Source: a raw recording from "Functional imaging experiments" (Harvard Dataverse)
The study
Two-photon imaging of one mushroom body output neuron type (MBON03, MBON04 or MBON22) in 27 tethered adult Drosophila, each recorded in five 5-min trials: alone, before, during, and 1 h and 2 h after a second fly entered the arena. Flies were apparently single- or group-housed (inferred from file labels).

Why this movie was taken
It is one recording of many, collected to compare activity across social situations and housing; it was not chosen for what it shows. This is trial 2 of 5 for one head-fixed female on an air-supported ball, labelled "gro" (inferred group-housed); the second fly is in a waiting room, out of sight. The alone trial is the control. MBON03 (MBON-beta'2mp) neurites express GCaMP6s and tdTomato. Three panels, same field: top, green, GCaMP6s (calcium); middle, GCaMP6s dF/F, black (0 or less) to pale yellow (3.5 or more), F0 being each pixel's 20th percentile; bottom, magenta, calcium-insensitive tdTomato. Single plane, 0.311 µm/pixel, orientation unknown; 300 frames, 1.00 s apart (each the mean of 8 raw frames), 0 to 300.6 s. No timed stimulus; walking is not shown. Rigidly aligned and smoothed; focal drift, deformation and bleaching are uncorrected, so changes shared with tdTomato may not be calcium. The authors excluded the first minute because laser onset appeared to affect fluorescence.

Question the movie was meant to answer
Does calcium in MBON03 neurites change during this trial, where and when, and is any change independent of tdTomato?

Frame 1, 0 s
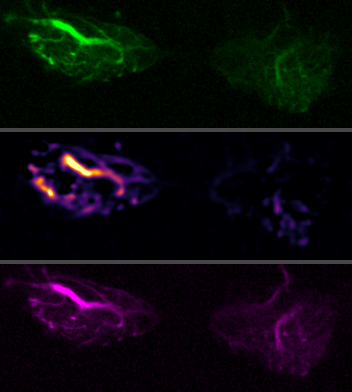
MBON03 is a mushroom body output neuron, with one cell per hemisphere in published maps. Its dendrites collect Kenyon cell input in the β'2 compartment, and its glutamatergic axon carries the result to other brain regions. In other work, local dopamine release adjusts these Kenyon cell synapses, so the output can reflect experience and internal state. Here the fly is on the ball with a second fly nearby but unseen, and the question is whether MBON03 calcium changes without a timed cue.

The two separate arbors are probably the left and right counterparts. One has a thick primary neurite that splits into finer, beaded branches; the other is a fainter, diffuse mesh around a curved neurite. tdTomato shows the same asymmetry, so much of the brightness difference comes from how the plane cuts each arbor or from expression, not activity.

The first arbor starts far above its own baseline: dF/F reaches the top of the scale in the trunk and is high in a cluster of peripheral branches, while the other arbor is only slightly raised. This could be high calcium at the start, but it falls in the laser-onset minute, and a trunk later leaving focus would give the same pattern. Whether tdTomato falls alongside GCaMP6s will help separate these.

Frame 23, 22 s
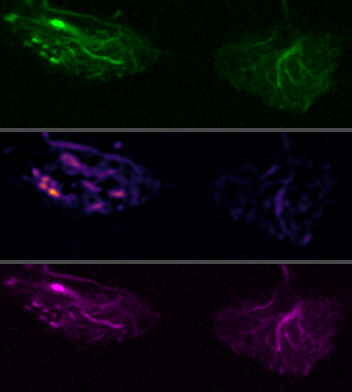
The MBON03 arbors are moving through the imaging plane, and this explains most of the apparent drop in activity. The first arbor's thick primary neurite holds near the top of the dF/F scale, dips at 7 s, recovers by 9 s and collapses at 20 s. tdTomato repeats each step: by 22 s the trunk has shrunk to a short bright stub while other branches and separate beads appear. The opposite arbor shifts too, showing more of its branching neurite in both markers, so the brain is probably moving or tilting as a whole. Fly movement, such as walking or proboscis or abdominal muscle contraction, is a plausible but unseen cause.

The earlier focus explanation is therefore favoured over high calcium in the trunk. The peripheral branch cluster stays raised after the trunk fades, but tdTomato also shows bright beads there.

The fine mesh behaves differently. Its GCaMP6s brightens within a second of scan onset, clearly in the opposite arbor and more weakly in the first, fades by 9-11 s and rises again at 16-17 s, while tdTomato holds nearly the same section and brightness. The first of these may be an effect of laser onset. The second, about a fifth relative to tdTomato in the opposite arbor, is probably a real calcium transient, although it still falls in the laser-onset minute.

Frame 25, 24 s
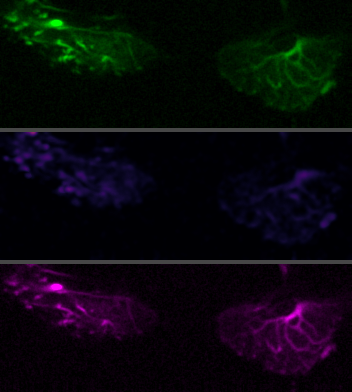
MBON03's arbors jump to a new position in the imaging plane, and the first arbor's dF/F collapses without evidence that the neuron fell silent. At 23 s, old and new branches appear superimposed, as expected if the tissue moved partway through that averaged second. By 24 s the long oblique branch and peripheral beads have gone from both GCaMP6s and tdTomato, and short, thick branches have replaced them. The opposite arbor instead exposes its branch point and curved daughter neurites in both markers, with only a faint dF/F rise, so tilt or a depth shift of the brain fits better than synchronized signalling. A brief body movement is a plausible cause.

The peripheral cluster, left open earlier, now looks mainly structural because its dF/F disappears with its tdTomato beads. The bright trunk stub has almost no dF/F, so its GCaMP6s brightness is close to its own baseline. A faint rise remains across the first arbor, but a small calcium contribution cannot be separated from the new section.

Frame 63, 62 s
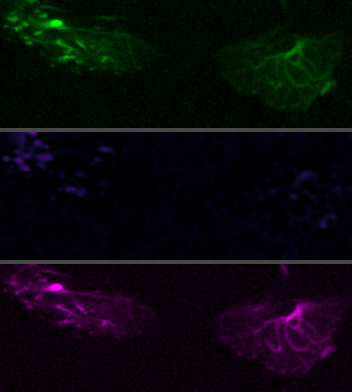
MBON03 calcium probably rises twice here, apart from movement, mainly in the opposite arbor. The brain shifts between two positions: by 27-30 s the first arbor's long oblique branch and its beads are back in both markers, and the 24 s section returns for a few seconds at 32-34 s and again at 49 s. Such reversibility fits a posture change or a repeated body movement, though neither is visible.

At 31 s GCaMP6s brightens through the opposite arbor's fine mesh while tdTomato is almost the same as at 29 s. The signal outlasts the next shift, holds through 35 s and is gone by 38-40 s, with little change in the first arbor. A longer rise follows from 47 to 58 s, joined by the first arbor at about 52-58 s, and ends by 62 s.

The returns allow matched comparisons. At 62 s tdTomato shows nearly the same branches as at 24 s, with similar brightness, yet GCaMP6s is dimmer across the fine mesh of both arbors and dF/F there is almost gone. Part of the faint rise at 24 s was therefore probably calcium. Rises and falls in both directions argue against simple bleaching or laser-onset decay. Weak shared input to both neurons is possible, but small depth shifts remain an alternative. The isolated bright dF/F beads still follow the section.

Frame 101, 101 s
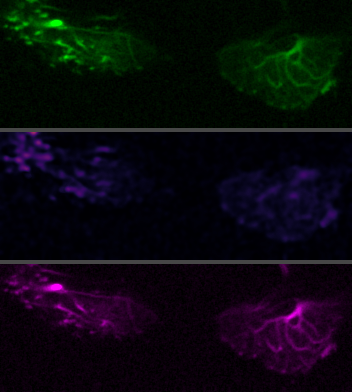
MBON03 calcium probably rises across both arbors by 101 s, the strongest evidence so far of a change independent of movement, after two smaller rises. The brain keeps shifting between nearby depths: the first arbor's long oblique branch enters by 75 s, and the 62 s section returns at 85-87 s, leaves by 95 s and returns at 99-101 s. The bead signal, including its peak at 81 s, largely follows these shifts and says little about activity.

A brief mesh rise shared by both arbors peaks at 72-74 s and is gone by 77 s. Another, mainly in the opposite arbor, is present at 83-85 s and has faded by 87 s in the same section. The matched sections at 62, 87 and 101 s then separate movement from calcium. tdTomato is nearly unchanged, yet only at 101 s does GCaMP6s brighten through the fine mesh, with dF/F filling the opposite arbor and spreading weakly across the first. The step takes about one second: relative to tdTomato, the opposite mesh gains about a quarter between 100 and 101 s.

Return to this position left the mesh low at 87 s, so position alone is a poor explanation. A rise throughout both arbors suggests shared Kenyon cell input or a common internal or motor state, but the trigger is unseen. Whether the rise lasts is still open.

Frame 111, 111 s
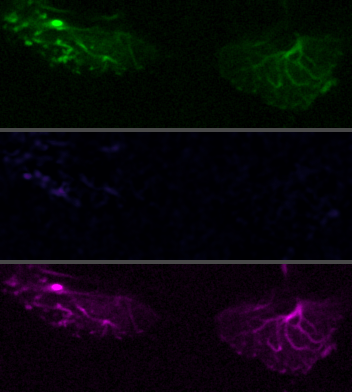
MBON03 calcium probably returns to baseline in both arbors, so the rise at 101 s was a transient lasting several seconds. The fine-mesh dF/F stays up through 104 s even though the brain changes depth at 103 s, weakens by 106 s, has largely gone by 108 s and is absent at 111 s.

Two matched sections support this. The mesh is lower at 109 s than at 101 s, and lower at 111 s than at 103-104 s, while tdTomato shows nearly the same branches at similar brightness within each pair. Neither depth nor bleaching explains a signal that outlasts one shift and then fades in both sections. GCaMP6s usually decays within a second or two, so input to the neurons probably waned gradually. The near-parallel fall in both arbors fits a shared drive, such as Kenyon cell input or behavioural state.

The beads and thick branches behave differently: they brighten at 108 s as the mesh fades, probably because of a small depth shift rather than local calcium.

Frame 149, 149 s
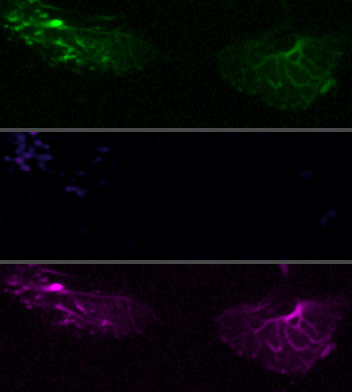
MBON03 probably has a second calcium rise since 101 s in both arbors, in two steps, which ends by 130 s and leaves the neurons quiet through 149 s. The brain alternates between two nearby sections. The first step comes between 116 and 117 s: tdTomato holds the same section at similar brightness, yet mesh GCaMP6s increases in both arbors, most clearly in the opposite one. It stays up across the next shift and climbs to a peak at 123-124 s. The sections at 111, 124, 130 and 143 s also match. tdTomato is similar among them, but only at 124 s does dF/F fill the opposite arbor's mesh and spread faintly across the first. The drive is again probably shared, from Kenyon cell input or behavioural state, with no visible trigger.

The peripheral beads mostly follow position: the cluster is raised at 117, 136 and 149 s, and most at 146-147 s, when the other section returns over a dark mesh. Its stronger signal at 117 s probably includes calcium, because the mesh rises with it.

By 149 s the fine mesh is at or below baseline while tdTomato persists. This fits low calcium input, although faster GCaMP6s bleaching is not excluded.

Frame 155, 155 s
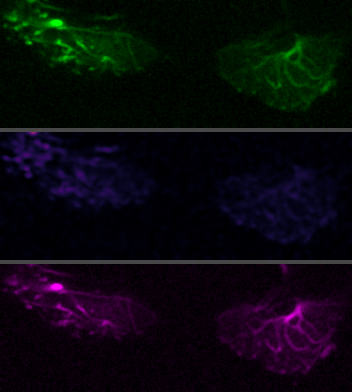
MBON03 calcium probably rises again in both arbors, in two quick steps. Between 149 and 151 s GCaMP6s increases in both fine meshes together, although dF/F is still faint. It slips back slightly at 153 s, then climbs through 154 s and fills both meshes at 155 s. tdTomato shows nearly the same branches at 149, 151 and 155 s and gains far less, so a small depth shift is unlikely to explain the rise. By 155 s the gain relative to tdTomato is large in both arbors, more than a third, and comparable between them.

The parallel steps again fit shared Kenyon cell input or a behavioural-state signal, with no visible trigger. The peripheral beads instead peak around 153-154 s and weaken slightly as the mesh rises, so they probably still reflect position in large part.

This recovery makes GCaMP6s bleaching a poor explanation for the quiet mesh at 149 s; low calcium input fits better.

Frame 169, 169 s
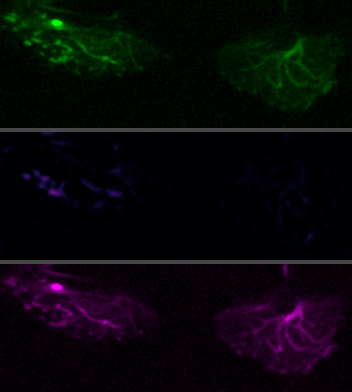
MBON03 calcium probably falls back, jumps again in both arbors, and returns near baseline by 169 s. The 155 s rise is hard to follow at 157 s because the brain moves: dF/F peaks in beads and thick branches, but tdTomato also shows an elongated trunk stub and rearranged branches. The first arbor's distal mesh is already dimmer in dF/F then, and both meshes are weak by 160 s. Between 160 and 161 s dF/F refills both at once, stays up at 164 s, fades by 167 s and is nearly gone at 169 s.

Both ends are well supported. tdTomato shows nearly the same branches at 160 and 161 s and is, if anything, slightly dimmer at the onset, and it is closely matched again from 164 to 169 s. A rise within about a second followed by a loss over about 8 s suggests abrupt recruitment of shared input that then wanes, rather than GCaMP6s decay alone, with no visible trigger.

The first arbor's beads and long branch stay raised as its mesh fades, so their residual dF/F probably reflects position more than local calcium.

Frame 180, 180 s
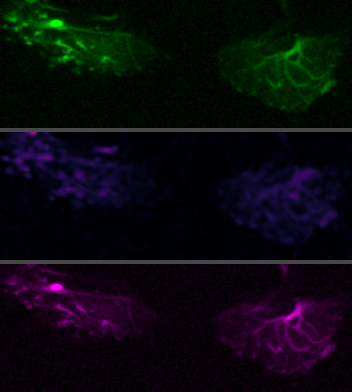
MBON03 calcium probably rises again in both arbors, this time building over about 6 s rather than jumping. Both fine meshes are quiet through 173 s. GCaMP6s relative to tdTomato then starts up in both at 174-176 s and climbs in near parallel. dF/F becomes visible in the opposite arbor by 175-176 s and in the dimmer first arbor by 178 s, and it strengthens in both by 180 s.

The brain again changes section, but both positions support a rise. The section with the long oblique branch at 169 s returns at 178 s, and the one at 171 s is close to that at 180 s. In each pair tdTomato shows similar branches without matching brightening, while mesh signal is clearly higher later. The opposite arbor's apparent lead in dF/F is therefore probably only its clearer mesh. Gradually increasing shared Kenyon cell input or a changing behavioural state could drive this, with no visible trigger.

The first arbor's beads peak at 173 s while its mesh is dark and the tdTomato trunk stub lengthens, so that peak is probably mostly movement.

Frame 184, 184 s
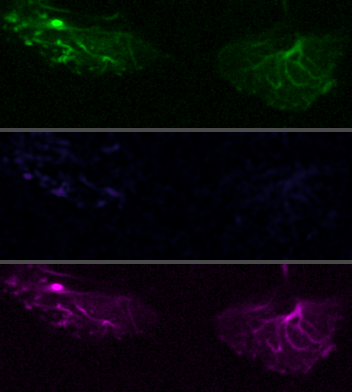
MBON03 calcium probably falls back in both arbors after its peak at 180 s. The mesh is still raised at 181 s, drops by 182 s, and is close to baseline by 184 s, with a small remainder in GCaMP6s relative to tdTomato. The fall is steady rather than stepwise, and similar to the declines after 124 and 157 s. It could come from input that wanes over a few seconds, or from input that stopped sooner and left slowly clearing calcium and GCaMP6s decay.

The brain still moves, but 180 and 183 s are a close match: tdTomato shows nearly the same branches at similar brightness, while dF/F is much lower in both arbors. The last step is less certain because the long oblique branch enters at 184 s.

The first arbor's peripheral beads also fall between 180 and 183 s without matching tdTomato loss. My earlier reading of them as mostly positional was therefore too strong: they probably share this calcium rise, with movement added, as in the patchy peak at 181 s.

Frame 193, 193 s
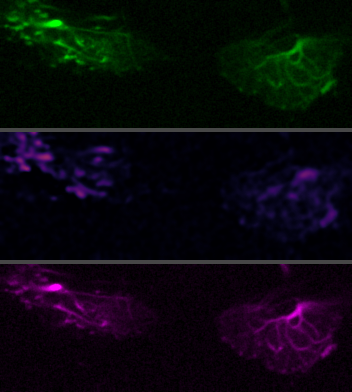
MBON03 calcium probably rises again in both arbors, after the last of the previous mesh signal disappears by 187 s. By 189 s dF/F is back in both meshes, and by 191 s it fills them diffusely. tdTomato shows nearly the same branches at similar brightness from 187 to 190 s, and the 185 and 191 s sections also look similar, so this build-up is unlikely to be movement alone. Its parallel timing again fits shared Kenyon cell input or behavioural state, with no visible trigger.

The first arbor's peripheral beads rise with the mesh up to 190 s without matching tdTomato gain, supporting a calcium contribution. They weaken at 191 s while the mesh strengthens, probably because of a small depth shift.

At 193 s the brain moves: tdTomato shows an elongated trunk stub and rearranged branches in both arbors. The patchy dF/F in beads and thick branches is therefore largely positional. The meshes are nonetheless still raised relative to tdTomato, and the opposite one is at its highest of this rise, so calcium is probably still up.

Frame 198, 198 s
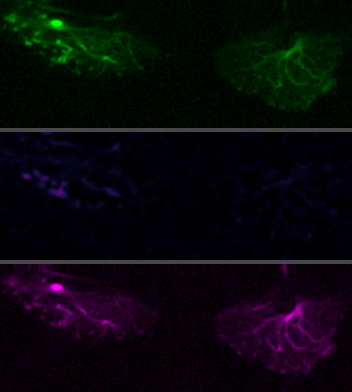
MBON03 calcium probably falls back to near baseline in both arbors by 197-198 s, ending the rise that began near 188 s. The brain's movement dominates the first part. dF/F peaks at 194 s as the tdTomato trunk stub lengthens slightly, then drops sharply at 195 s as the stub shortens and the opposite arbor's branch-point loop disappears. That one-second fall is therefore largely a change of section, not a sudden loss of input.

The opposite arbor's fine mesh gives better evidence: faint, diffuse dF/F persists at 195-196 s, then is mostly gone by 197-198 s, while tdTomato shows broadly similar branches without matching dimming. This slower tail fits shared input that had waned, followed by GCaMP6s decay, although a small depth shift may contribute.

The first arbor's lower beads and long oblique branch instead gain slight dF/F by 198 s as that branch sharpens in tdTomato, so this late signal is probably positional rather than a new calcium rise.

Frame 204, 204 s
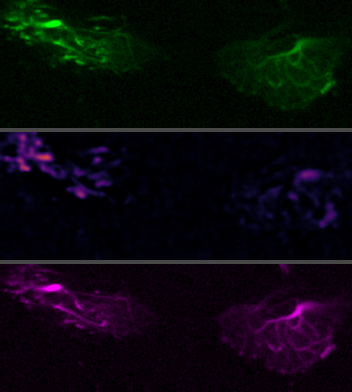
MBON03 stays quiet in both arbors through 200 s, and then the brain moves, so the new dF/F gives no clear evidence of another calcium rise. Between 200 and 202 s the first arbor's beads and long branch are replaced by another set. The loop at the opposite arbor's branch point, lost at 195 s, also returns, as expected if the tissue moved back toward its earlier position, probably with posture or a body movement.

The strongest dF/F by 204 s lies in the lengthening trunk stub, nearby beads, and the opposite arbor's thick neurite and edge branch. tdTomato gains or rearranges in these same places, while the first arbor's distal mesh is dark. The faint, diffuse signal in both meshes at 201 s could include a brief calcium rise, but it coincides with the shift.

The beads raised at 198-200 s lose their dF/F as that section leaves, which supports the positional reading of that late signal.

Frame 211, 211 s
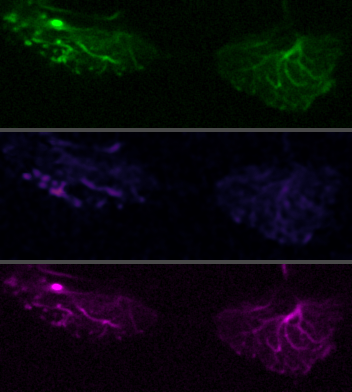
MBON03 calcium probably rises again in both arbors at 205-206 s and is still up at 211 s. The brain settles back toward an earlier section over the same interval. From 204 to 209 s the first arbor's tdTomato trunk stub shortens to a compact spot, and the long oblique branch and lower beads re-enter. The opposite arbor's branch-point loop opens into separate curved neurites. The strong dF/F in the trunk stub and nearby beads falls meanwhile, supporting the positional reading of the 204 s peak.

The mesh tells a different story. tdTomato shows nearly the same branches at 203 and 206 s at similar brightness, yet GCaMP6s in the fine mesh gains about a sixth relative to it in both arbors. This ratio slips back only partly as the section changes at 207-210 s. From 210 to 211 s dF/F fills the opposite arbor's mesh again, with tdTomato almost unchanged, while the first arbor holds its raised level. Input to the two neurons therefore probably persists through the movement. The parallel onset again fits shared Kenyon cell input or behavioural state, with no visible trigger.

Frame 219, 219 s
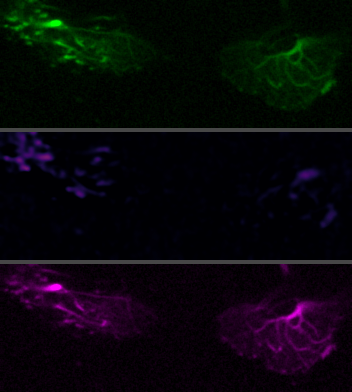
MBON03 calcium falls back from its raised level in both arbors, with one brief rebound. The increase seen at 211 s holds through 212-213 s, weakens by 214 s and is mostly gone by 215 s. tdTomato shows nearly the same branches at 212 and 215 s, yet the mesh signal is far lower at 215 s. A fall over about 3 s fits shared input that stopped fairly quickly, followed by GCaMP6s decay. At 216-217 s the mesh signal recovers slightly in both arbors with tdTomato hardly changed, so a small second pulse of input is probable. It is gone by 219 s, when the section resembles that at 214 s but the mesh is dark.

The first arbor's lower beads and long branch dim with the mesh between 212 and 215 s without matching tdTomato loss, so they probably share this transient. The beads near the trunk and the opposite arbor's thick neurite instead brighten at 214 and 219 s, when the brain moves and the branch-point loop reappears. Their dF/F persists at 219 s over a dark mesh, so it is probably positional.

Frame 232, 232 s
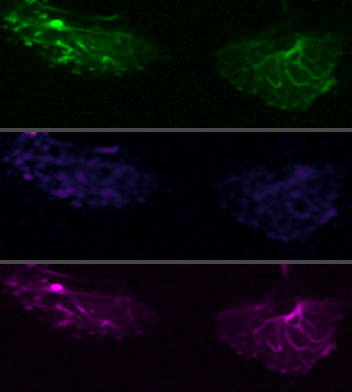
MBON03 calcium probably rises strongly in both arbors, after a quiet spell that lasts through 227 s. Faint dF/F appears in both fine meshes at 228 s, fills them by 229-230 s and is stronger still at 232 s, now reaching the first arbor's distal mesh. Most of the increase comes within about two seconds, followed by a slower climb. The sections at 227 and 229 s match, and so do 223 and 232 s: tdTomato shows nearly the same compact trunk stub and branches at similar brightness, yet the meshes go from dark to filled. Relative to tdTomato, mesh GCaMP6s is about 40% higher at 232 s than at 223 s in both arbors. A quick recruitment of shared Kenyon cell input, or a change of behavioural state that then persists, fits best, with no visible trigger.

The beads near the trunk follow movement more closely. They peak at 221 s over a dark mesh while the tdTomato stub lengthens, and collapse by 223 s as it shortens, supporting the positional reading at 219 s. They brighten again at 230 s and weaken by 232 s while the mesh stays raised, so a small depth shift probably adds to the calcium rise there.

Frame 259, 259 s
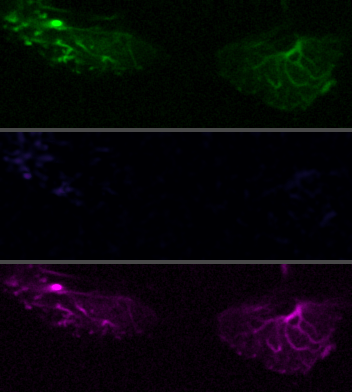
MBON03 calcium stays raised for about 20 s after 232 s, with a renewed rise at 247 s that is stronger in the opposite arbor, and returns near baseline only by 259 s. GCaMP6s relative to tdTomato stays high in both meshes to 235 s, dips at 236-237 s, recovers by 238-239 s and then drifts down. By 241 s the brain has moved, bringing the first arbor's long oblique branch and lower beads into both markers, so their dF/F peak is probably largely positional.

Between 246 and 247 s the opposite arbor's mesh brightens again with little change in tdTomato. It holds near its 232 s level through 250 s, outlasting a brief shift at 248 s, and fades by 253-255 s. The first arbor rises about half as much relative to tdTomato, and its dF/F stays faint. The 248 and 255 s sections match closely, yet the mesh is clearly lower at 255 s in both arbors. Input to the two neurons was therefore probably unequal here, although depth may affect the arbors differently.

Patchy dF/F at 255 s in the upper beads and the opposite arbor's thick neurite, over a faint mesh, suggests a depth shift. The end points, 232 and 259 s, are well matched in tdTomato, so the final loss of the mesh signal is unlikely to be movement.

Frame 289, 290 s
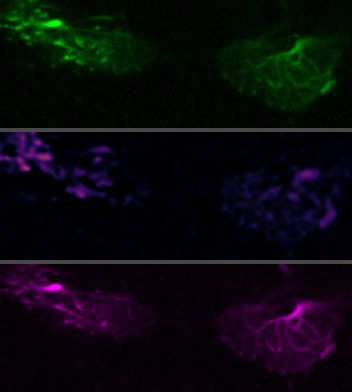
MBON03 calcium probably rises twice here, at 264-268 s and again by 285-290 s, while the brain keeps shifting between two positions. In the first rise the opposite arbor's mesh fills with dF/F at 264-266 s. Its mesh is darker at 259 s in nearly the section seen at 264 s, and again at 279 s in the section seen at 265 s, so movement alone is unlikely. The first arbor rises less, and the signal has faded by 271-274 s.

The meshes are then quiet to about 280 s. GCaMP6s relative to tdTomato creeps up in both arbors from 283-286 s and peaks near 290 s. The best comparison is 279 with 290 s: tdTomato shows a similar lengthened trunk stub and branch-point loop with little brightening, yet dF/F in the opposite arbor goes from a few thick branches to most of the fine mesh. The first arbor's faint distal mesh also gains, by roughly half to two-thirds as much relative to tdTomato, although its dF/F looks weak because the dF/F scale damps dim structures. Shared Kenyon cell input or behavioural state fits, with unequal drive or a small depth difference adding to the imbalance.

The first arbor's beads and the opposite arbor's thick neurite brighten at 269, 279 and 290 s, each time the trunk stub lengthens. Their dF/F, including the 269 s peak, is therefore probably largely positional.

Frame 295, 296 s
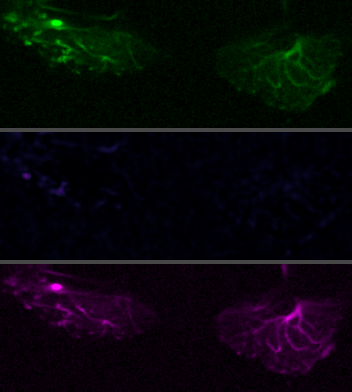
MBON03 calcium probably falls back in both arbors by 296 s, though not quite in step. The opposite arbor's mesh is still filled at 291 s and weakens by 292-293 s, while tdTomato keeps the same trunk stub, branches and brightness, so this first drop is unlikely to be movement. The first arbor's faint mesh holds its raised level through 292 s relative to tdTomato and comes down at 293-294 s, a second or so later. Shared input with a slightly different course on each side is possible, but so short an offset is near the limit of this signal.

The brain then moves at 294 s: the tdTomato trunk stub becomes compact and lower branches sharpen. The opposite mesh remains diffusely raised there, then fades almost completely by 296 s with broadly similar tdTomato. Decline over about 5 s in two sections fits waning Kenyon cell input or behavioural state, although the shift hides whether the fall was continuous.

The first arbor's beads separate from this decline. They hold through 293 s as the mesh weakens, then drop within a second as the section changes, supporting their largely positional reading.

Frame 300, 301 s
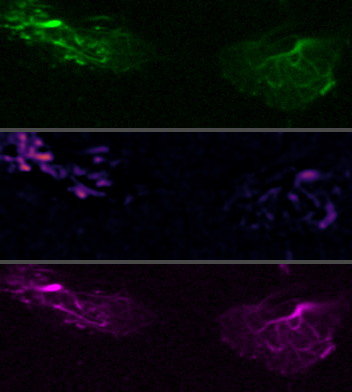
MBON03 is quiet in both arbors through 298 s, and the brain then moves, perhaps with a small new calcium rise as the trial ends. From 296 to 298 s tdTomato holds nearly the same section and both meshes remain near baseline, confirming that the 290 s rise is over.

At 299 s the tissue begins to shift. By 300-301 s the first arbor's tdTomato trunk stub lengthens, a long oblique branch sharpens, and a small loop closes at the opposite arbor's branch point. The strongest dF/F appears alongside these changes, in the upper beads, oblique branch, and the opposite arbor's thick neurite and edge branch, while the first arbor's distal mesh stays dark. Posture or a body movement is again a plausible, unseen cause. The patchy signal along the opposite arbor's finer branches exceeds that at 278-279 s in almost the same section, by about a tenth relative to tdTomato, so part of it may be calcium. The rise is small and cut off by the end of the recording.

Across the trial, the best evidence for tdTomato-independent calcium remains the diffuse mesh transients, often shared by both arbors. Their link to the hidden fly is untested here.

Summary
MBON03 collects Kenyon cell input in the mushroom body β'2 compartment and sends glutamatergic output to other brain regions; each cell's dendrites lie in the hemisphere opposite its cell body (PMC4273437). In other work, dopamine adjusts these input synapses. Here two arbors, probably left and right counterparts, were followed in a fly with an unseen neighbour. Early on, movement dominated: the first arbor's bright trunk at 0 s shrank to a stub by 22 s in both markers, and the brain then shifted repeatedly between a few recurring positions. Against this, calcium probably rose and fell in the fine mesh around 72-74, 101-105, 117-124, 154-157, 161-164, 177-182, 189-194, 206-213, 229-239, 247-251, 264-268 and 285-292 s, usually in both arbors. Rises at 16-17, 31-35 and 47-58 s fall in the laser-onset minute and are less secure; a small one at 83-85 s was mainly in the opposite arbor. Most lasted several seconds, with quiet gaps such as 111, 149 and 223 s. Parallel timing suggests shared Kenyon cell input or behavioural state. The trial ended at 301 s in movement, perhaps with a small new rise.

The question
Yes, probably. Calcium changes as brief, diffuse mesh transients across both arbors, recurring at irregular intervals, with mesh GCaMP6s gaining up to about 40% relative to tdTomato. The best evidence is pairs of frames with nearly matching tdTomato but different mesh signal: 87 and 101 s, 116 and 117 s, 149 and 155 s, 160 and 161 s, 164 and 169 s, 180 and 183 s, 203 and 206 s, 223 and 232 s, and 279 and 290 s. After the first minute, the section in view accounts for less than a tenth of the variation in mesh GCaMP6s relative to tdTomato. By contrast, the largest dF/F, in the 0 s trunk and in beads and thick branches at 219 and 301 s, largely follows tdTomato rearrangement. A single plane leaves small depth shifts possible, so amplitudes are uncertain. The same fly's alone trial shows similar, somewhat smaller transients in both arbors, so a second fly is not needed for them.

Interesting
First, the transients recur without a timed cue and the two arbors follow each other closely: after the first minute their tdTomato-normalised signals correlate at about 0.9, best at zero lag. This could reflect a shared drive, such as walking or arousal; I am confident in the synchrony, but not in its cause. Volumetric imaging with ball tracking, repeated with Kenyon cells silenced, would test it.

Second, the arbors are not always equal: the opposite arbor rose more at 31-35, 247-251 and 264-266 s, while at 155 and 232 s they rose by similar amounts. Input may be partly independent on each side, but confidence is low because depth affects the arbors differently. tdTomato-normalised volumetric traces from both arbors would test this.

Third, the brain returns to the same few positions, perhaps marking repeated postures or muscle contractions; the returns are clear, the cause is a guess. Calcium rises show no consistent lead or lag relative to these shifts, so whatever moves the brain does not by itself explain the transients. Simultaneous body video would identify the movement. Imaging flies that express a calcium-insensitive GFP in place of GCaMP6s would show how much apparent dF/F such movement creates.

